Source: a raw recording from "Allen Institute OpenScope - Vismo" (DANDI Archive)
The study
Awake head-fixed mice, free to run on a wheel, watch moving random dots while a multiplane two-photon microscope records V1 and higher visual areas. It asks how cortical cell types and areas process visual motion and figure-ground interactions.

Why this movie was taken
It is one of many recordings varying patch, background, direction, coherence, speed, density or patch size; here patch size varies. It was not chosen for its content and may be uneventful. Pvalb-Cre;Ai162 mouse 731327 expresses GCaMP6s in parvalbumin (PV) inhibitory interneurons; brightening reports calcium rises that follow firing. Left: V1, 269 µm deep. Right: anterolateral area AL, 165 µm deep. The planes were recorded together, each with its own fixed contrast. Pixels are 0.936 µm; 158 frames cover 0 to 49.69 s (about 0.32 s each, three raw frames averaged, 1 px smoothing). No dots until 6.9 s, then 1 s of dots every 1.5 s: patch (146 to 460 screen px), background or both, 100% coherence. Mean running was 8 cm/s in 7.5-10 s, 0 in the other bins before 25 s, then 2-9 cm/s. Planes were already motion-corrected; no bleaching correction was made. Averaging blurs fast events, and only 2 of 8 planes are shown.

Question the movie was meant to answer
Do PV cells in V1 and AL change brightness over the clip, and how does any change relate to the dots, patch size or running?

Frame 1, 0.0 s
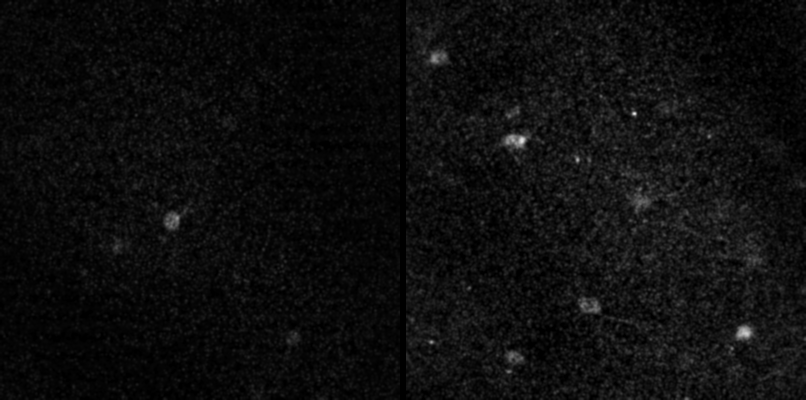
PV interneurons, mostly fast-spiking basket cells in other studies, are sampled here in two connected visual areas. They receive thalamic and local pyramidal input and inhibit the somata of nearby pyramidal cells, which sets response gain and keeps excitation in check. They typically pool many neighbours and so tend to be broadly tuned. Larger moving patches should recruit more excitatory drive, but also surround suppression, partly through somatostatin cells that inhibit PV cells; running can shift their activity too. The experiment can therefore ask whether dots, patch size or locomotion moves PV calcium in V1 and AL.

For now the screen has no dots and the mouse is still, so this is a single snapshot of resting signal. PV somata are sparse, as expected for a minority class: one clear cell and two faint ones in V1, and about half a dozen distinct cells in AL. One AL soma is a ring around a dim centre, consistent with GCaMP6s being excluded from the nucleus, and a thin process runs near it, probably its neurite. The brighter AL cells may be firing tonically or simply express more indicator; one frame cannot say. Because contrast is set separately, V1's dimness does not mean weaker activity.

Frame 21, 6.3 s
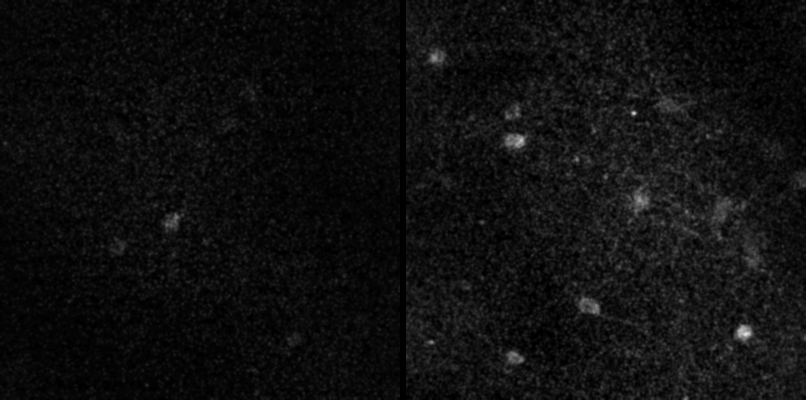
With no dots and the mouse still, the PV network idles as a whole, but single cells do not stay flat. Neuropil in both areas and the main V1 soma show no rise. Against that steady background, the central AL soma nearly doubles by 2 s, dips near 5 s and is again well above its start by 6.3 s. Two compact AL somata, including the one at the plane's near edge, brighten by about 40-50% around 3.8 s and fall back by 5 s. One V1 neighbour also rises between 1 and 3 s and returns. These rises last one to a few seconds and peak at different times, as scattered spontaneous firing bouts would. They give the baseline for judging the dots, which start just after this frame.

The central cell's radiating processes stand out by 2.2-3.2 s, showing the multipolar form typical of many PV basket cells, and blur again by 6.3 s. The ring-shaped cell's long neurite lengthens and fades over much the same period, and its continuity with the soma supports its being that cell's own process. Calcium entering dendrites could explain this. But two cells' thin processes appear together while the ring-shaped soma changes little, so a slight depth shift of the tissue, which motion correction within the plane cannot remove, is also likely and may add to the somatic changes.

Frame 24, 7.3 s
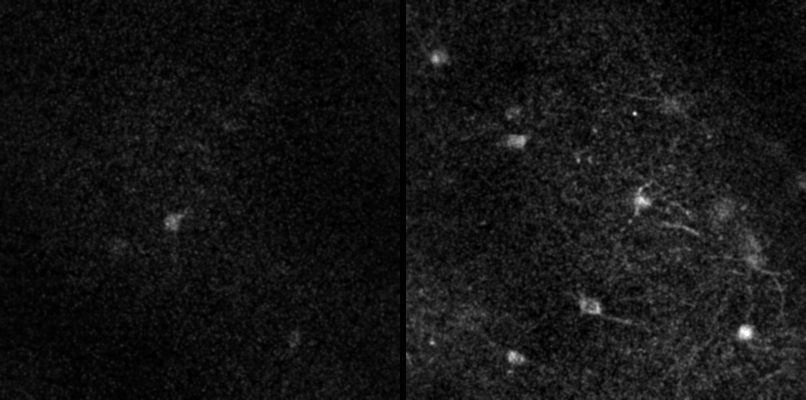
PV cells in AL brighten as the first dots appear. The neuropil, flat until 6.6 s, gains about half by 7.3 s. The central soma rises by about 70% over the same second, the near-edge soma by about a third, and the ring-shaped cell and the compact cell beyond it also gain; only some compact cells farther from the central arbor show little change. The central cell and others reveal curved, branching processes. In V1, the neuropil also rises and the main cell begins to brighten.

The first rise comes in the 0.3 s that opens with the dots (from 6.9 s), before the tissue shows any clear sideways shift and while mean running is still zero, so thalamic and pyramidal input driven by the dots is the simplest explanation. In other recordings from this mouse with no measured running, PV cells in V1 and AL also brightened once dots began, which shows that running is not required. A startle-like rise in arousal at the first dots could contribute.

The processes themselves are weaker evidence. At 6.6 s, before any dots, a curved process already lies below the central cell and then fades as others appear, so changing focus probably helps to reveal them. Running is recorded from the 7.5-10 s bin, and one presentation says nothing about patch size.

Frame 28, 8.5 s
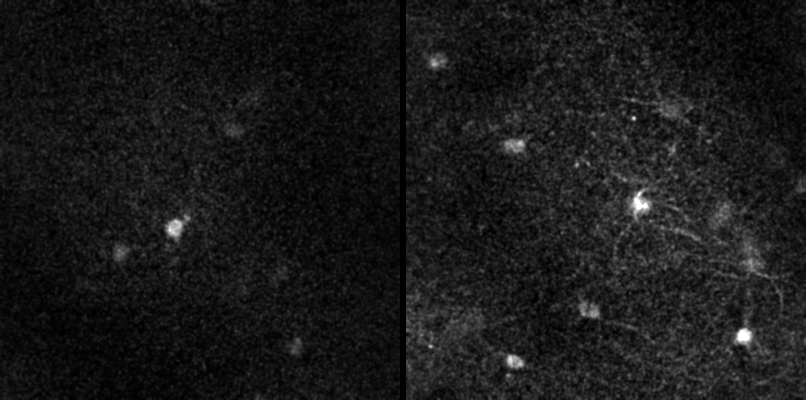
PV cells in V1 now show their first strong rise in calcium, while AL's earlier rise continues in some cells. The main V1 soma brightens step by step to about two and a half times its 7.3 s level. Its dimmer neighbour and a faint cell farther off rise too. In AL, the central soma gains a further 70% or so and the near-edge soma keeps climbing, while the ring-shaped cell and compact cells farther from the arbor change little. A build-up over about a second fits GCaMP6s summing repeated spikes.

The AL rise began with the dots, before any sign of movement. The steep part of V1's rise instead starts at about 7.6 s, when running begins in the binned record and the tissue starts to shift. The first dots (6.9-7.9 s) probably drive these cells through thalamic and pyramidal input, and running can add excitation through arousal and neuromodulators. From here the two overlap and cannot be separated, and one presentation says nothing about patch size.

Movement still contributes: both planes shift together by several micrometres, the largest displacement so far, and in AL the ring-shaped soma dims and loses its outline while a faint cell disappears. Focus could therefore inflate individual changes, though the steady V1 rise looks more like activity than the earlier flickering processes did.

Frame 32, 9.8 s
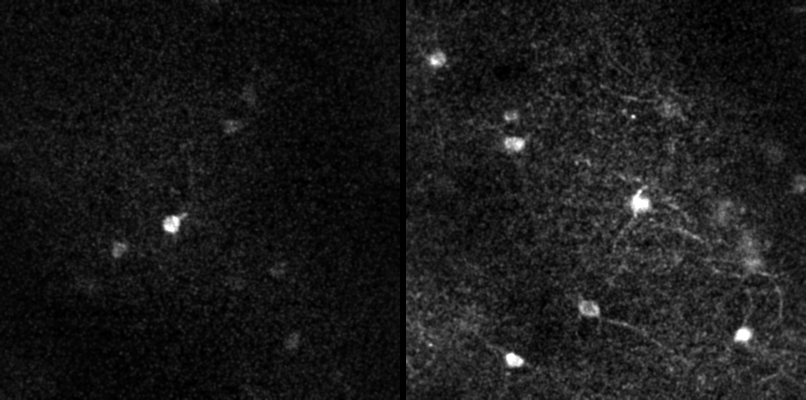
PV cells in both areas climb further, and the AL response now spreads to cells that had lagged. The main V1 soma brightens through about 9.2 s and stays high. In AL, the compact cell beyond the ring-shaped one and two compact cells far from the central arbor gain roughly 70-100%, the ring-shaped soma rises by about half, and the central soma fills out, while the near-edge soma holds. AL neuropil reaches its highest level so far.

The second dots, with the largest patch, ran from about 8.4 to 9.4 s, and mean running is 8 cm/s in this bin, so visual drive and locomotor arousal are both at work and remain inseparable. No clear dip across cells marks either break between dots. GCaMP6s decay can bridge 0.5 s gaps, so repeated visual drive would look sustained, but so would the arousal of continued running.

Focus is recovering too: the ring-shaped AL soma regains its dim nucleus and long neurite, the faint cell lost earlier returns, and a curved process reaches the near-edge soma. These returns support the earlier depth-shift reading, so part of AL's gain is probably movement. The recruitment of several separate somata, while another holds, is harder to explain by focus alone.

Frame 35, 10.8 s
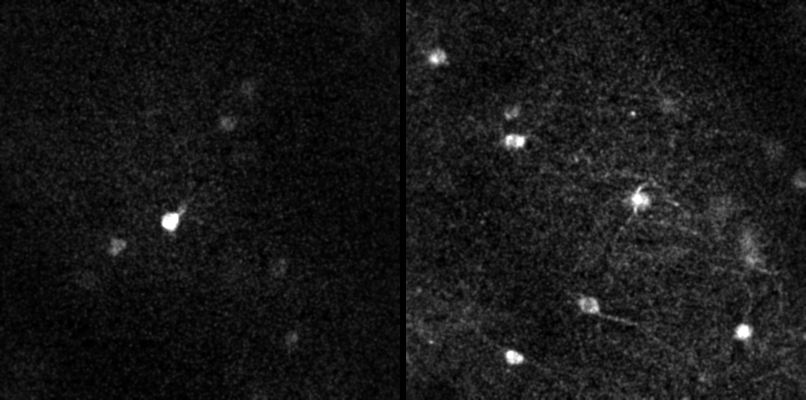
PV cells in V1 and most of AL stay near their peak although mean running falls to zero from 10 s. The main V1 soma climbs by about a fifth from 9.8 to 10.8 s and fills out, and its nearest neighbour rises too. In AL, the near-edge cell, the ring-shaped cell, the compact cell beyond it and compact cells far from the central arbor hold or gain slightly. Only the central soma and the diffuse neuropil ease, the soma by about a tenth and the neuropil by about a fifth.

The third dots (about 9.9-10.9 s) cover most of this interval, so continuing visual drive is a plausible source of the plateau. This weakens a purely locomotor explanation but does not exclude it, because arousal can outlast running and GCaMP6s decays slowly; running within the bins could also have stopped at any moment near 10 s.

The easing in AL's central cell and neuropil could be a fading running-related component, but focus is still changing: the central cell's processes blur at 10.4 s and partly sharpen again by 10.8 s. With most AL somata still high, there is no real divergence between the areas.

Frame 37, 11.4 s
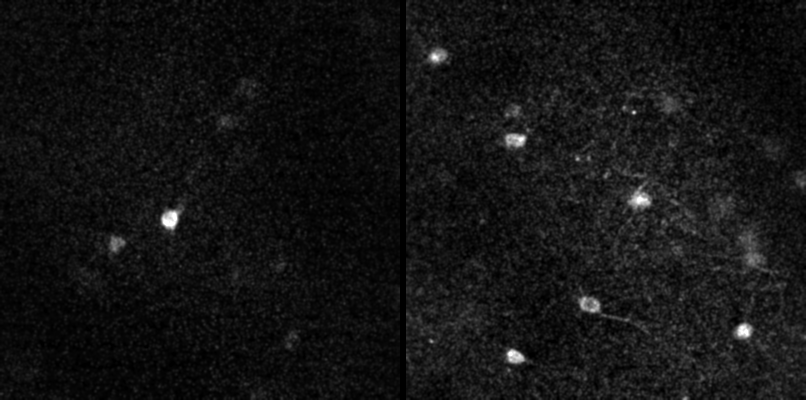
PV cells in both areas ease as the third dots end, more clearly in AL than in V1. In AL, every measured soma dims by 10-20% from 10.8 to 11.4 s and the neuropil loses about a quarter. In V1, the main soma dims by about a tenth and its short process fades; two faint neighbours weaken, but the nearest one does not.

This interval is mostly the break after the third dots (about 10.9-11.4 s), so GCaMP6s decay after reduced firing is plausible. The earlier breaks, during the running bout, showed no comparable fall. Fading arousal after the mouse stopped may therefore have removed a component that had bridged those gaps, though one break cannot establish this. That so many AL somata and the neuropil fall together favours a shared loss of drive.

Focus also contributes: the central AL cell's curved processes sharpen at 11.1 s then fade, while the ring-shaped soma gains a crisper outline. V1's small dip spans only one frame step, so it is not yet a trend.

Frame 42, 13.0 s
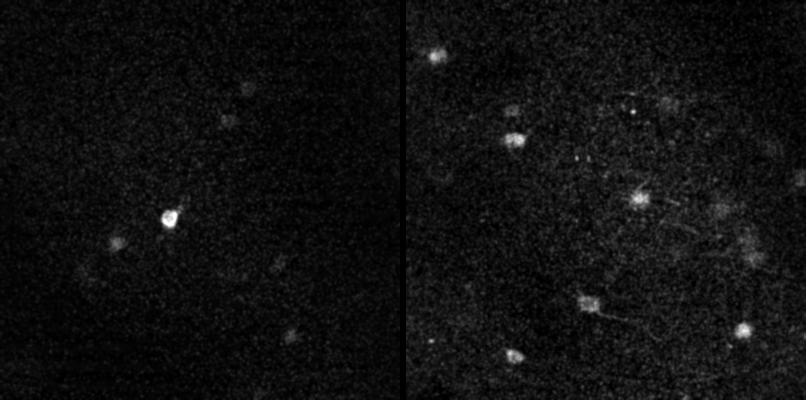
PV cells in both areas hold through the fourth dots (about 11.4-12.4 s) and then fall, with the mouse still. In V1, the main soma stays near its peak and its nearest neighbour stays high until the dots end; the neighbour then loses about a quarter and the main soma a few percent by 13.0 s, when a darker centre shows, consistent with a nucleus that excludes GCaMP6s. In AL, one compact cell far from the central arbor and the ring-shaped cell pause during the dots, while the central, near-edge and beyond-ring somata decline throughout; the last has lost over 40%. AL neuropil is back at its pre-dot level by 12.7-13.0 s.

If the dots alone had driven the earlier rise, this presentation should probably have renewed it. A pause followed by a fall suggests that the dots slow the decline without reversing it, while a contribution from running or arousal fades. But this was the smallest patch, and adaptation is also possible, so the weak response does not rule out visual drive. The fifth dots are too recent to judge.

Focus still shifts, as AL processes come and go, but so broad a decline is mainly activity.

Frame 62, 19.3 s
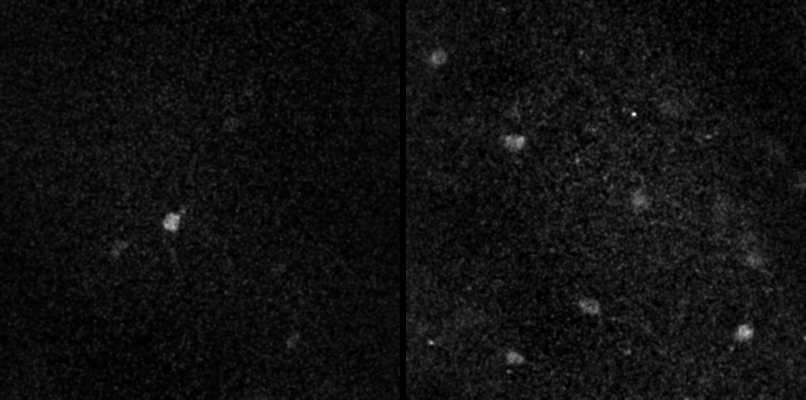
PV cells settle to lower calcium while the mouse stays still, but the two areas settle differently. The AL somata return to about their level before any dots, the central and ring-shaped cells even slightly below it, and AL neuropil is back at baseline. The main V1 soma, still bright at 13.9 s, falls by 15.5 s and then levels off at about two and a half times its pre-dot brightness; another V1 cell also stays raised, while the nearest neighbour returns to baseline.

The loss of most of the rise despite repeated dots fits waning arousal after running, adaptation, or both. The V1 plateau, which has stopped decaying, suggests that dots at 1.5 s intervals still supply steady drive there. In recordings from this mouse without measured running, the corresponding V1 cell likewise stayed raised through the dot series, so running is not required for this.

An AL change follows the seventh onset (15.9 s), which is the largest patch: by 16.1-16.5 s the neuropil gains about a quarter and the near-edge soma, reached by a process, rises. This fits a visual response, although the appearing process suggests that focus helps. The ninth presentation has only begun, and one such event cannot establish a patch-size effect.

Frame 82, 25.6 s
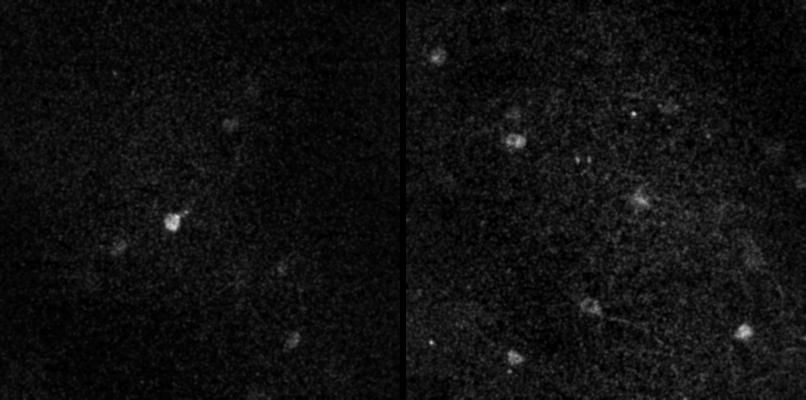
Three AL PV cells partly recover while the mouse stays still, so activity there is not confined to running. The central soma doubles from its 19.3 s level by about 22.5 s, with radiating processes; the compact cell beyond the ring-shaped one rises by about half and the near-edge cell by about a third over much the same time. All ease by 25.6 s, while the ring-shaped cell stays flat. Firing driven by dots, or by arousal without running, could do this, and the recovery argues against bleaching as the whole cause of the earlier dimming.

Depth movement is an alternative for part of it. The ring-shaped cell's neurite appears at 21.5-22.5 s, nearly vanishes and returns at 25.6 s, and the near-edge cell briefly shows a process at 22.5 s. But tissue displacement is small in this period, and several somata brighten together.

The main V1 soma holds nearly steady through four further dot onsets, still about two and a half times its pre-dot level. Averaged over the eight presentations during stillness (12.9-23.4 s), the near-edge AL soma is about 8% brighter during dots than around them, only weakly above noise, so any single response is small. Running resumes only in the bin starting at 25 s, too recently to judge with GCaMP6s.

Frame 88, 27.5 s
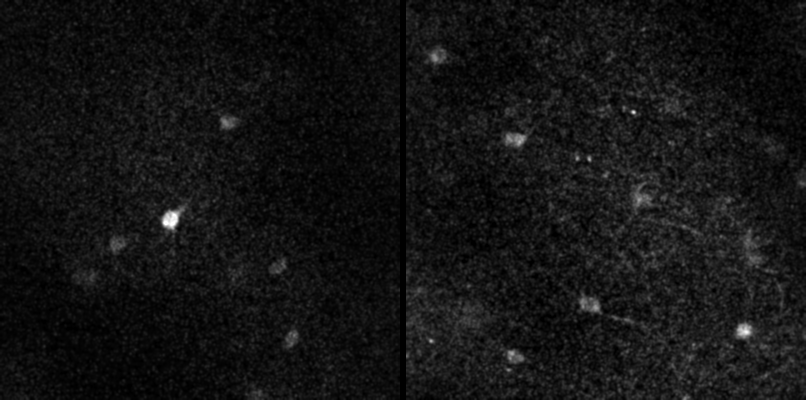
PV cells in V1 raise their calcium again as the mouse resumes running. The main soma begins to brighten at about 26.0 s, in the break between dots, and by 27.5 s has gained about 60%. One dim neighbour becomes clearly brighter by 27.2-27.5 s, and others are easier to see.

This is a second V1 rise associated with running, and it starts before the dots of 26.4-27.4 s, whereas presentations during stillness evoked at most small changes. It strengthens the case for arousal or locomotion exciting these cells, perhaps through neuromodulators or by raising the gain of visual input; in other work V1 PV cells were more active during locomotion both in darkness and with visual stimuli [PMC5030095]. The 26.4 s dots use the largest patch and overlap the later part of the rise, so a joint effect remains possible. Recovery also argues against bleaching as the whole cause of the earlier decline.

AL is only starting to follow: its neuropil rises by about a third from 26.6 s and the near-edge soma turns upward from 26.9 s, while the central soma and the other compact cells hold or dim slightly. Curved processes sharpen and the ring-shaped cell's neurite comes and goes. Cells in both planes shift together from about 26.9 s, so running-related depth movement may add to these later changes.

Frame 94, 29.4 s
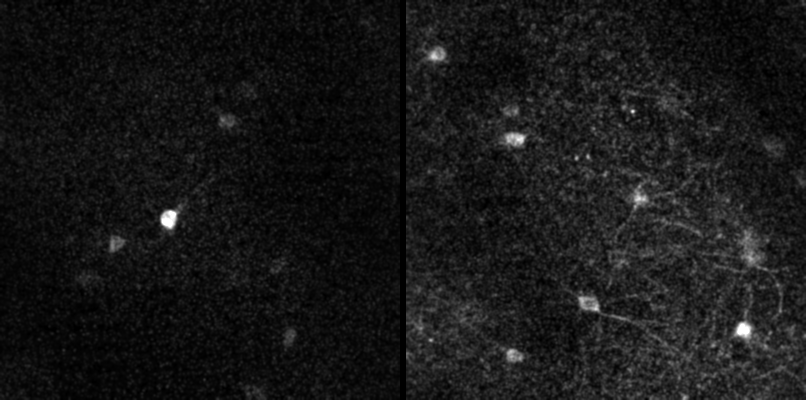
Most PV cells in AL now join the running-associated rise, roughly two seconds after V1 began. The near-edge soma, already climbing from about 26.9 s, gains a further 60% by 29.4 s. Compact cells far from the central arbor brighten from about 28.2 s and the central soma from 28.5 s; the ring-shaped cell starts to follow by 29.4 s, while the compact cell beyond it has barely risen. The cells thus join one after another. Continued running or arousal probably raises firing, and the dots from 27.9 to 28.9 s may add excitation that running amplifies. A few cells cannot establish a true lag between areas, and at the first bout AL did not trail V1.

The fine arbors follow a different course. The central cell's descending process appears at 28.5-28.8 s, fades at 29.1 s and returns at 29.4 s with several others, as the ring-shaped soma and its long neurite sharpen. That abrupt, shared change fits depth movement better, although dendritic calcium may help make the processes visible.

In V1, the main soma climbs to near the top of its display range and its nearest neighbour gains about half, while two other faint cells fade, so the rise is not uniform, or focus has shifted there too.

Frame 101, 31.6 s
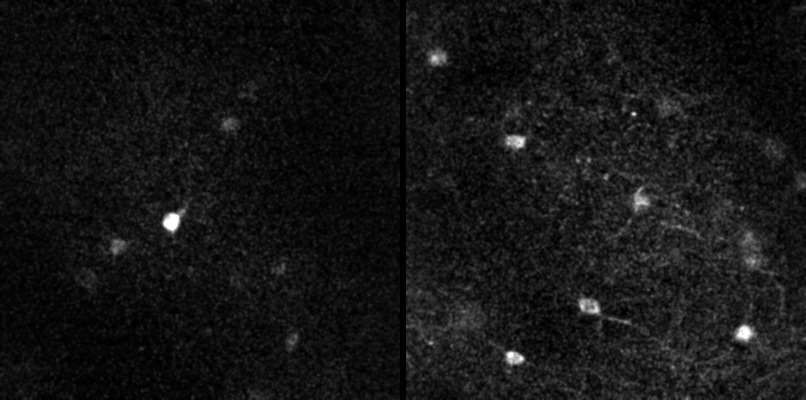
PV cells in both areas hold the raised calcium of this running bout, while part of AL's response peaks and eases. The main V1 soma stays bright throughout, though so near the top of its display range that a further rise could be hidden; its faint neighbours only flicker. In AL, the near-edge cell is fullest around 29.8 s and a compact cell beyond the ring-shaped soma brightens by 30.1 s; both stay bright. The central soma peaks near 30.1 s, then weakens by 31.0 s as the diffuse neuropil signal fades.

The AL peak falls within the dots of 29.4-30.4 s and the easing spans the break, so brief visual excitation on top of sustained arousal is plausible. But the next dots (from 30.9 s) bring no clear renewed rise by 31.6 s, which leaves a dot response, and any effect of patch size, unproven. Different cell time courses argue against one uniform brightness change. Still, the ring-shaped cell's neurite shortens while its soma stays clear, and cells in both planes shift slightly together, so depth movement probably removes some of the arbor and neuropil signal.

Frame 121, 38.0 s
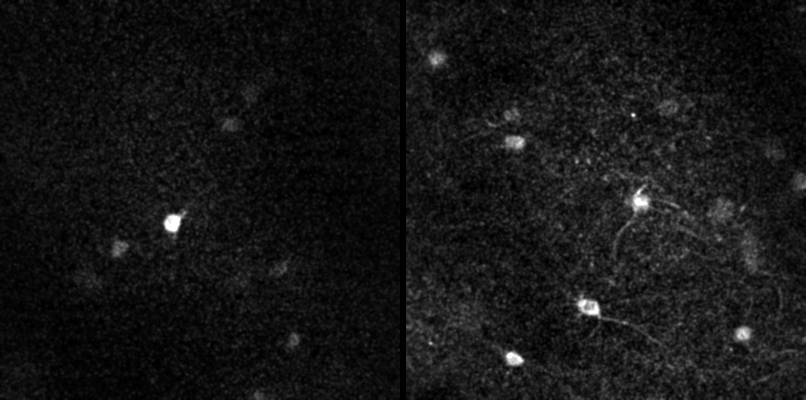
PV cells split into groups as the mouse speeds up. Mean running is 2 cm/s until 35 s, then 7 and 9 cm/s in the next two bins. The main V1 soma, its neighbours and three AL cells sag to a low near 34-36 s. From about 36 s the ring-shaped soma doubles, the compact cell beyond it gains about 80% and the central soma about 70% from its low; the main V1 soma fills out again and another V1 cell reaches its highest level so far. The near-edge cell instead dims by about a third after 31.6 s, and compact AL cells far from the arbor also stay low.

The recovery begins during the faster bin, about as locomotor or arousal drive should be increasing, and its last part spans the dots of 36.9-37.9 s. Faster running is therefore a good candidate for the rise, with visual excitation possibly added; earlier dots in this interval brought no matching rise across cells.

Depth movement is a rival: the central cell's descending process is clear at 33.9 s, nearly lost at 35.8 s and long again at 38.0 s, while the ring-shaped cell's neurite lengthens. But the cells that gain and lose do not follow a simple gradient across the plane, as one tilted shift would predict, so different inputs to different PV cells are also likely.

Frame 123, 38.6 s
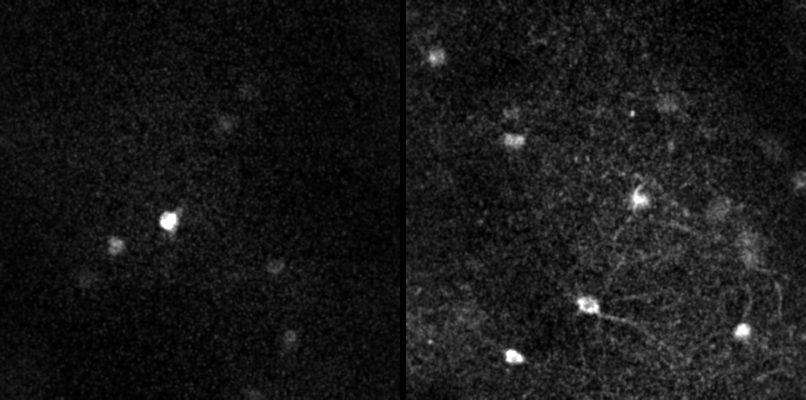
PV cells raise their calcium further during the fastest running of the clip (mean 9 cm/s from 37.5 s). The near-edge soma, which had sagged, gains over 40% by 38.6 s, the compact cell beyond the ring-shaped one brightens by about a tenth, and AL neuropil rises by about a fifth. In V1, the nearest dim neighbour brightens by over 40%, while the main soma stays at the top of its display range. The central and ring-shaped AL somata are already high and change little.

Most of the interval is the break between dots, and the near-edge soma had begun to recover by 38.3 s, before the new presentation (from 38.4 s, the largest patch). Strong locomotor arousal is therefore the likelier source, with visual drive only beginning to add.

Tissue movement contributes to what is seen in AL: the near-edge cell's curved process emerges just as the central cell's descending process breaks up and its side branches fade, and cells in both planes are displaced together. A tilted focal shift could add to the near-edge cell's gain, but the simultaneous rise of a V1 neighbour and of AL neuropil suggests real activity as well.

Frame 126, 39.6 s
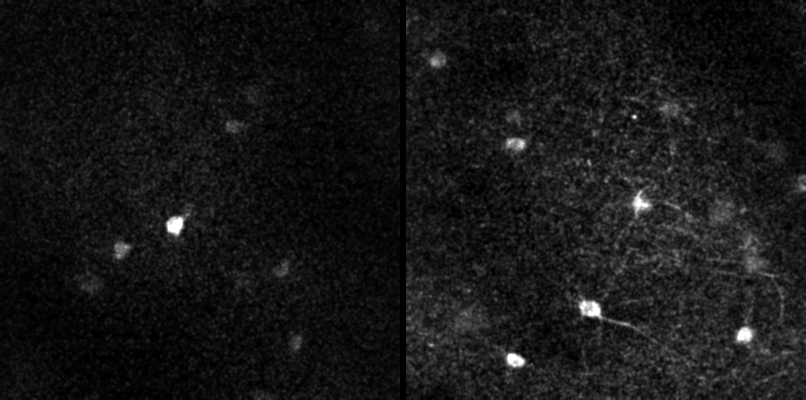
PV cells in both areas reach their shared high of this running bout during a full presentation of the largest patch (38.4-39.4 s). In AL, the compact cell beyond the ring-shaped one peaks at 38.9 s, the near-edge soma gains about a tenth and holds, and the ring-shaped soma keeps filling out to 39.6 s, while the central soma wavers and compact cells far from the arbor do not gain. In V1, the nearest neighbour, which has room to brighten, holds its new high through the dots. The main soma is too near the top of its display range to show any increase.

The mouse is running at about 9 cm/s, so strong arousal and a large moving patch act together, and either could explain this high. The rise had begun before the dots, which makes running the surer contributor. One presentation cannot test patch size.

In AL, the ring-shaped cell's neurite sharpens and the central cell shows a side process from 38.9 s while its descending one fades, and cells in both planes shift together between 38.9 and 39.2 s, so changing focus adds to individual changes. The near-edge soma, however, stays bright after its own process fades, so its recovery need not depend on focus alone.

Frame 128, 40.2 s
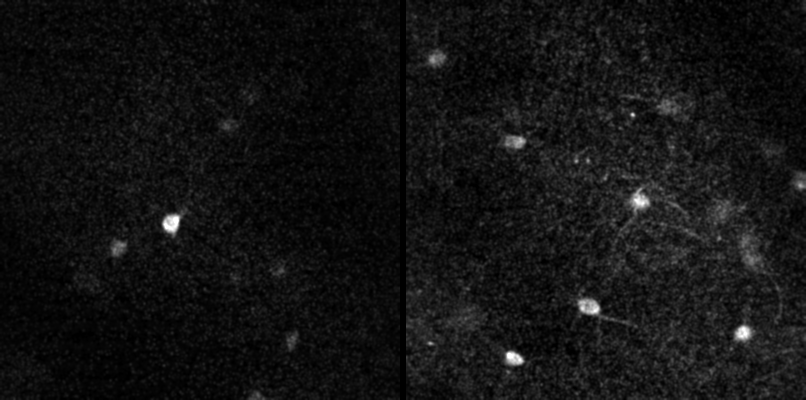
PV cells in both areas ease together as the mouse slows. Between 39.6 and 40.2 s the ring-shaped AL soma loses over a quarter, the near-edge soma and the compact cell beyond the ring-shaped one about 15% each, the central soma about a tenth, and AL neuropil about a fifth. In V1, the nearest neighbour loses about a quarter and the main soma enough for a darker centre to show, so it is no longer saturating its display range throughout.

Mean running drops from 9 to 3 cm/s at the 40 s bin, and most of this interval falls in the break after the largest patch (39.4-39.9 s). Fading locomotor drive, loss of visual drive, or both would let calcium decay in cells across both areas, and a fall of this size in 0.6 s is within reach of GCaMP6s decay. The next dots, with the smallest patch, are only 0.3 s old, too recent to judge.

Focus adds to it: the central AL cell's descending process returns by 40.2 s just as the ring-shaped cell's neurite shortens, so the ring-shaped soma's large drop is probably partly focal. A focal shift alone would be expected to spare or sharpen some of these cells, and all of them dim.

